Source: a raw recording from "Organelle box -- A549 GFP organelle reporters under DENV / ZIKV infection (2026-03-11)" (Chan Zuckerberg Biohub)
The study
Live A549 human lung adenocarcinoma cells, each well carrying one GFP-tagged organelle marker, were imaged in 3D on a spinning-disk confocal every 6 h, in two uninfected wells, a dengue-virus well and a Zika-virus well. The collection allows organelle markers and cell appearance to be followed over time with and without virus.

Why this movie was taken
It is one field of uninfected control well A1, one of 18 uninfected fields (wells A1 and B1) with this marker. Nobody chose it for what it shows, and it may be uneventful. Left: GFP-tagged MAP1LC3B, a marker for autophagosomes, as a maximum projection that may not span the cells' whole depth; shown reduced in size, at fixed contrast and gamma 0.7, and the brightest parts can saturate. Right: label-free phase of the same field, one plane. There is no nuclear, membrane or infection channel. Scale 0.353 µm per pixel (each panel about 210 µm wide). Only 4 frames, at 0, 6, 12 and 18 h after the first; cells can move, divide or detach unseen between them. Bleaching, drift and focus were not corrected. Fields of one well may overlap and are not independent replicates.

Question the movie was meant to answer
Without virus, how do the MAP1LC3B signal, its distribution within cells, and the cells' number, shape and position compare across the 18 h?

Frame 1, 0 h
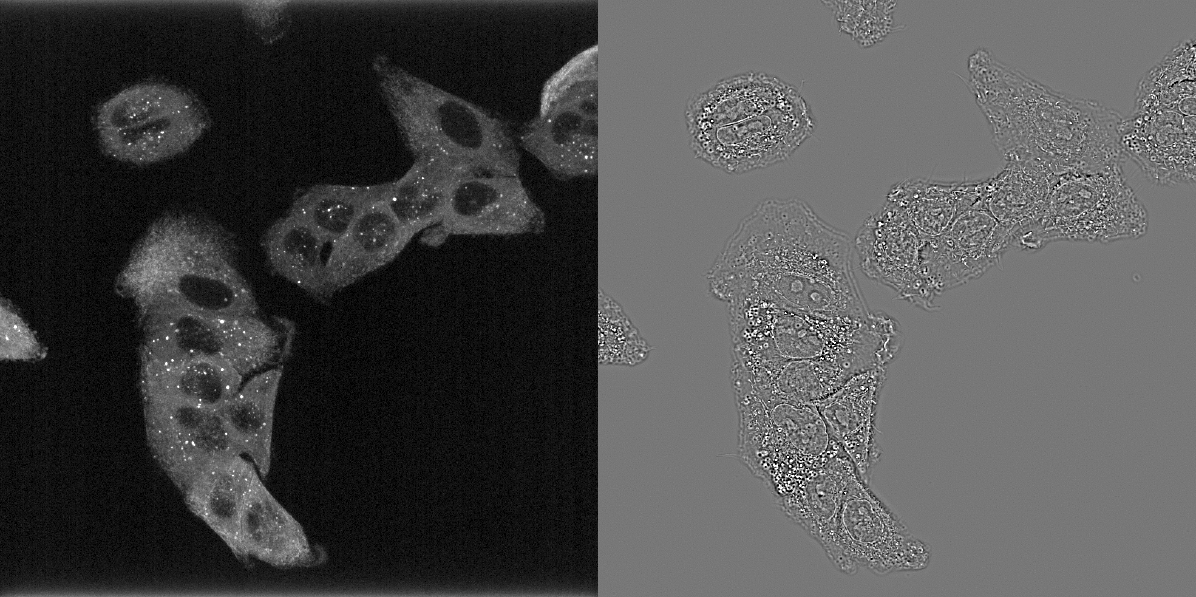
These A549 lung epithelial cells are running autophagy at what is probably a basal, housekeeping level, with GFP-MAP1LC3B present in two pools. From other work, newly made LC3B is trimmed by ATG4 and stays soluble (LC3-I) until ATG7, ATG3 and the ATG12-ATG5-ATG16L1 complex attach it to phosphatidylethanolamine on growing autophagosome membranes (LC3-II). Fusion with lysosomes then degrades the cargo and the inner-membrane LC3. Here the soluble pool probably accounts for the diffuse cytoplasmic haze, which is weaker in the nuclei, while the bright puncta are candidate autophagosomes. Puncta that appear over nuclei may lie above or below them, since this is a projection.

The cells differ in puncta load. Those in the middle of the elongated island carry many, several beside the nuclei, whereas the broadly spread cell at its end has strong diffuse signal but few large puncta. One isolated cell shows two closely apposed nuclear profiles, so it may be binucleate or a recently divided pair. Phase shows attached, spread cells in loose islands with ample free substrate and granular cytoplasm.

Without virus, the series asks how stable this state is as cells grow and move. Puncta number alone cannot separate faster autophagosome formation from slower lysosomal clearance.

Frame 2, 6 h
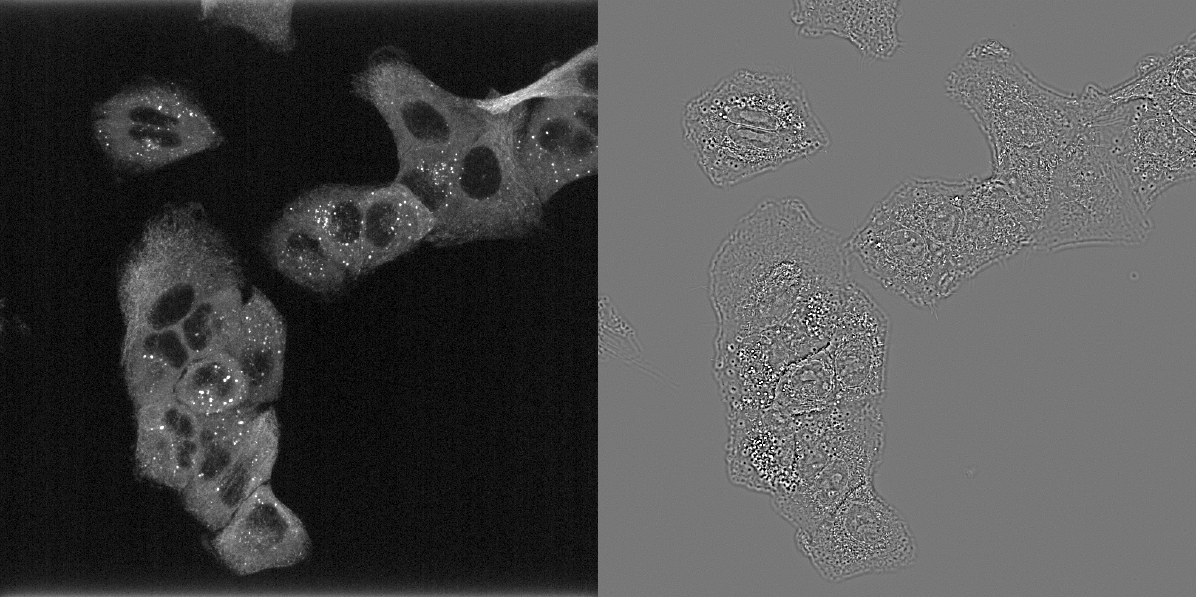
Visible autophagosome load rises in some cells while the islands remodel by movement. In the upper island, bright GFP-MAP1LC3B puncta have about doubled, from roughly 8 to 14 per 1,000 µm² of cell area, with dense clusters beside the nuclei of two cells. In the elongated island a compact, rounded cell holds a cluster of large puncta around and over its nucleus, but the island as a whole has no more than before, and its spread end cell stays mostly diffuse. Dynein, recruited through Rab7 and RILP, carries maturing autophagosomes toward the nucleus in other cells (PMC4906411), so transport could gather them; rounding also concentrates puncta in a projection, and slower lysosomal clearance is equally possible.

Cells have changed neighbours. The elongated island shows more nuclear profiles, several lobed, so an unseen division, cells moving in or multinucleation could contribute. The upper island's tip has just met the end cell's thin lamella, a narrow first contact seen in phase, and a bright, stretched cell now reaches the upper island from its other side. At the opposite field edge a bright cell has largely left, trailing fine fibres, probably retraction fibres.

The isolated cell keeps two parallel nuclei inside one outline, favouring binucleate over a recently divided pair.

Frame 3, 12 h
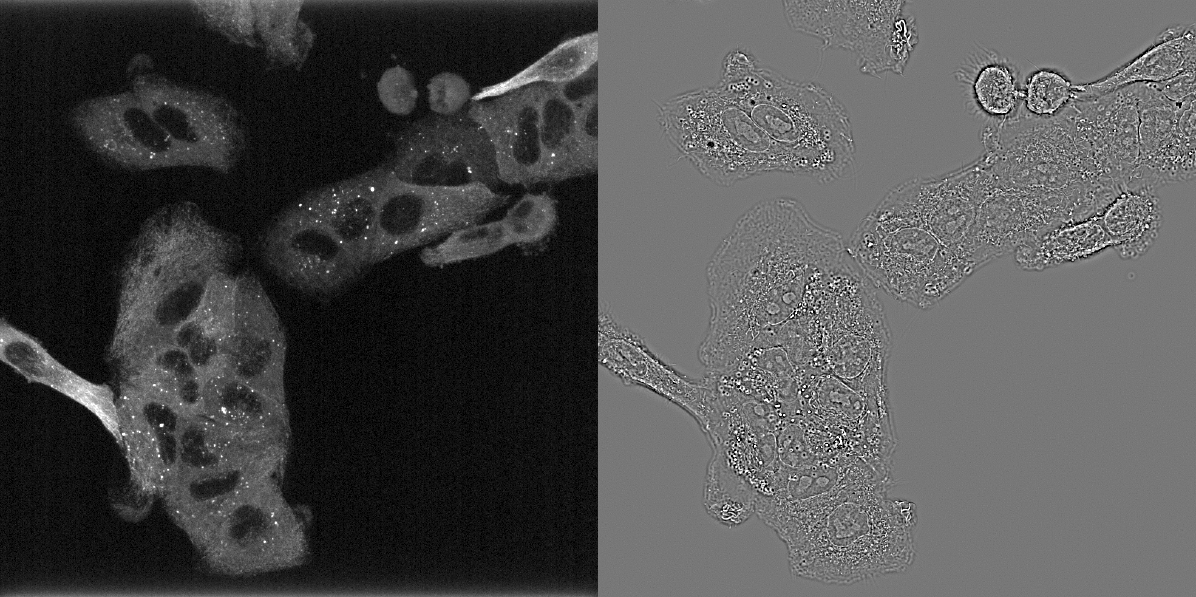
Cells at the upper island have been dividing. Two similarly sized round cells, about 15-16 µm across, are still joined by a narrow bridge, with retraction fibres reaching to the substrate, so they are very probably daughters late in cytokinesis. One shows a dim band facing its partner, probably its chromatin, which excludes GFP-MAP1LC3B. Their signal is almost wholly diffuse. Autophagosome synthesis is repressed in mitosis in other cells, though LC3 puncta are a poor readout of this (PMC7138195), and rounding blurs the contents. On the island's opposite margin a second compact pair lies abutted, blebbing at its edge, with small nuclei and few puncta. These are probably daughters somewhat further past division, although cells moving in cannot be excluded. No mother cell can be traced.

The perinuclear clusters seen at 6 h have thinned. In the elongated island the compact cell has apparently flattened back among its neighbours, keeping a small juxtanuclear cluster, and the upper island's bright puncta have fallen from about 14 to 9 per 1,000 µm². Those accumulations were temporary, through clearance, dispersal or changed geometry.

Clefts between cells have largely closed, and a bright, elongated cell has crawled in and touched the elongated island. The isolated cell has spread yet keeps two nuclei, strengthening the binucleate reading.

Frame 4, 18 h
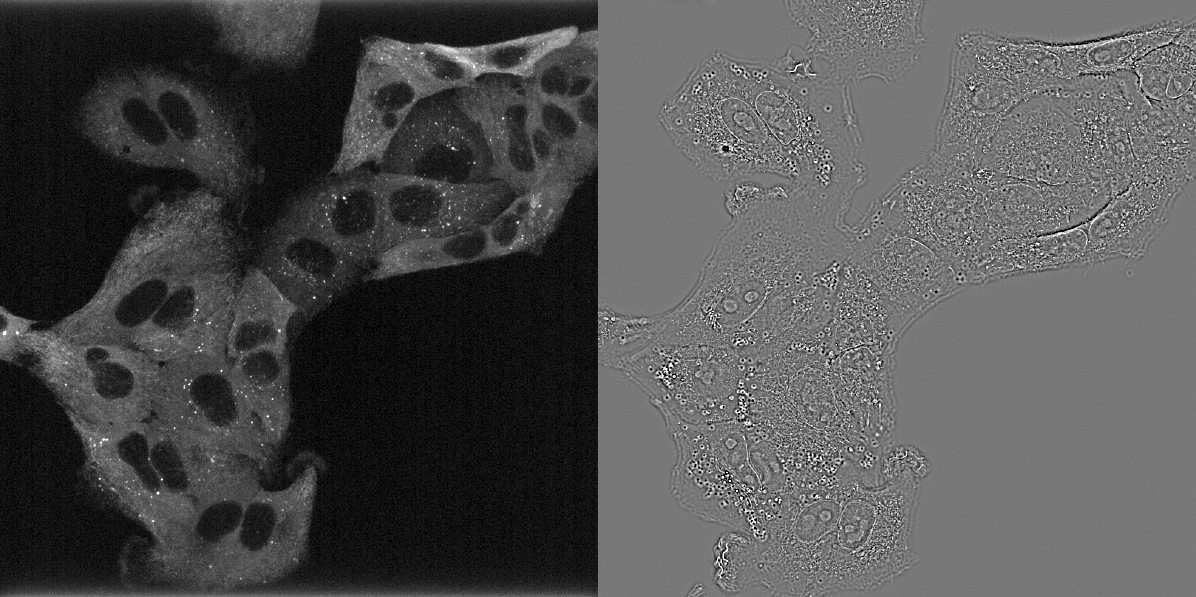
The islands are knitting into a more continuous sheet as cells spread; cells now cover about 44% of the field, against 34% at 12 h. The narrow contact between the elongated and upper islands has widened into a broad junction, and the isolated cell has pushed a thin lamella to the elongated island's edge, still with its paired nuclei. Both compact pairs are gone, and spread cells with GFP-MAP1LC3B-bright cytoplasm occupy the two margins where they lay, with two nuclei side by side at the second. This favours daughters that re-flattened over detaching cells, although six unseen hours prevent tracing them.

In the elongated island the juxtanuclear cluster is no longer visible, and puncta have halved to about 10 per 1,000 µm², most of them small and scattered. The isolated cell has lost nearly all its visible puncta too, while its diffuse signal has dimmed slightly. Lysosomal turnover outpacing autophagosome formation could explain this, but cleaner nuclear shadows suggest flatter cells or a shifted focal range. The upper island keeps its puncta density, so the loss is not field-wide.

Several cells show side-by-side nuclei, consistent with binucleation, though boundaries are uncertain. Small extra nuclear profiles also lie in cells at both margins where the pairs had been, possibly micronuclei from missegregated chromosomes or simply nuclear lobes. Uninfected cells still vary in puncta load without a sustained rise.

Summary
These A549 cells keep autophagy running at a probably basal level while they crawl, spread and divide. From other work, LC3 is lipidated onto growing autophagosomes and partly degraded after lysosomal fusion, so puncta reflect a balance between formation and clearance. At 0 h, loose islands carried diffuse GFP-MAP1LC3B plus puncta whose load differed from cell to cell. By 6 h, cells had changed neighbours, the two main islands had made a first narrow contact, and perinuclear puncta clusters had appeared in several cells, most of all in the upper island, where bright puncta about doubled. At 12 h those clusters had thinned, an elongated cell had joined the elongated island, and two compact pairs lay on the upper island's margins: one round pair still joined by a bridge, very probably finishing cytokinesis, and one probably a little later. Both pairs had mostly diffuse signal. By 18 h both were gone, spread cells occupied those margins, and the islands had merged into a more continuous sheet. Remaining puncta in the elongated island were mostly small and scattered, while the upper island kept its puncta density. Cell flattening or a shifted focal range could contribute to that change.

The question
The movie answers this partly. GFP-MAP1LC3B remained both diffuse and punctate, without a sustained rise. Detectable puncta numbered about 260, 270, 260 and 225 across the field, while cell-covered area grew from about 25% to 44%, so puncta per cell area fell by about half, from 23 to 11 per 1,000 µm². Three other uninfected fields, one from this well and two from the other, also had lower puncta density at 18 h than at 0 h as their cells spread, so the fall accompanies growth and flattening and need not mean less autophagy. Median signal over the cells fell by only about 12%. Within the field the timing differed: the upper island peaked at 6 h, the isolated cell lost its puncta after 6 h, and the elongated island thinned only between 12 and 18 h. Nuclear profiles rose from about 19 to about 27 by eye. Two probable divisions contributed, but cells entering the field and multinucleation prevent a reliable growth rate. Uncorrected bleaching and focus, the lack of a lysosomal block and six-hour gaps leave autophagic flux and individual cell histories unresolved.

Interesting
1. The isolated cell keeps two nuclei in all frames, paired profiles are common in the sheet at 18 h, and small extra nuclear profiles lie in cells where the compact pairs had been. This could mean failed cytokinesis, cell fusion or missegregated chromosomes forming micronuclei. Another uninfected field of this well holds a giant cell with a cluster of nuclei, so multinucleation occurs here without virus. Confidence is high for the isolated cell, low elsewhere. Test with membrane and DNA labels imaged every few minutes.

2. Diffuse GFP-MAP1LC3B looks streaked in the spread end cell's lamella at 6–18 h and in elongated cells. LC3 was first identified as a microtubule-associated protein, so some may lie along microtubules; membrane folds or thickness could look similar. Confidence is low. Test with a tubulin label, nocodazole and GFP alone.

3. The most granular cytoplasm in phase holds about twice the density of LC3 puncta found in the smoothest half of the cell area at every time. The granules still far outnumber the puncta in crowded patches, such as the one in the elongated island at 6 h. They could be lipid droplets, lysosomes or lamellar bodies, mostly not LC3-coated, and the link may only reflect thicker cytoplasm near nuclei. Confidence is moderate for the association, low for identity, since phase is one plane. Test with lipid and lysosome dyes, plus bafilomycin to check whether blocked clearance reveals LC3 on them.

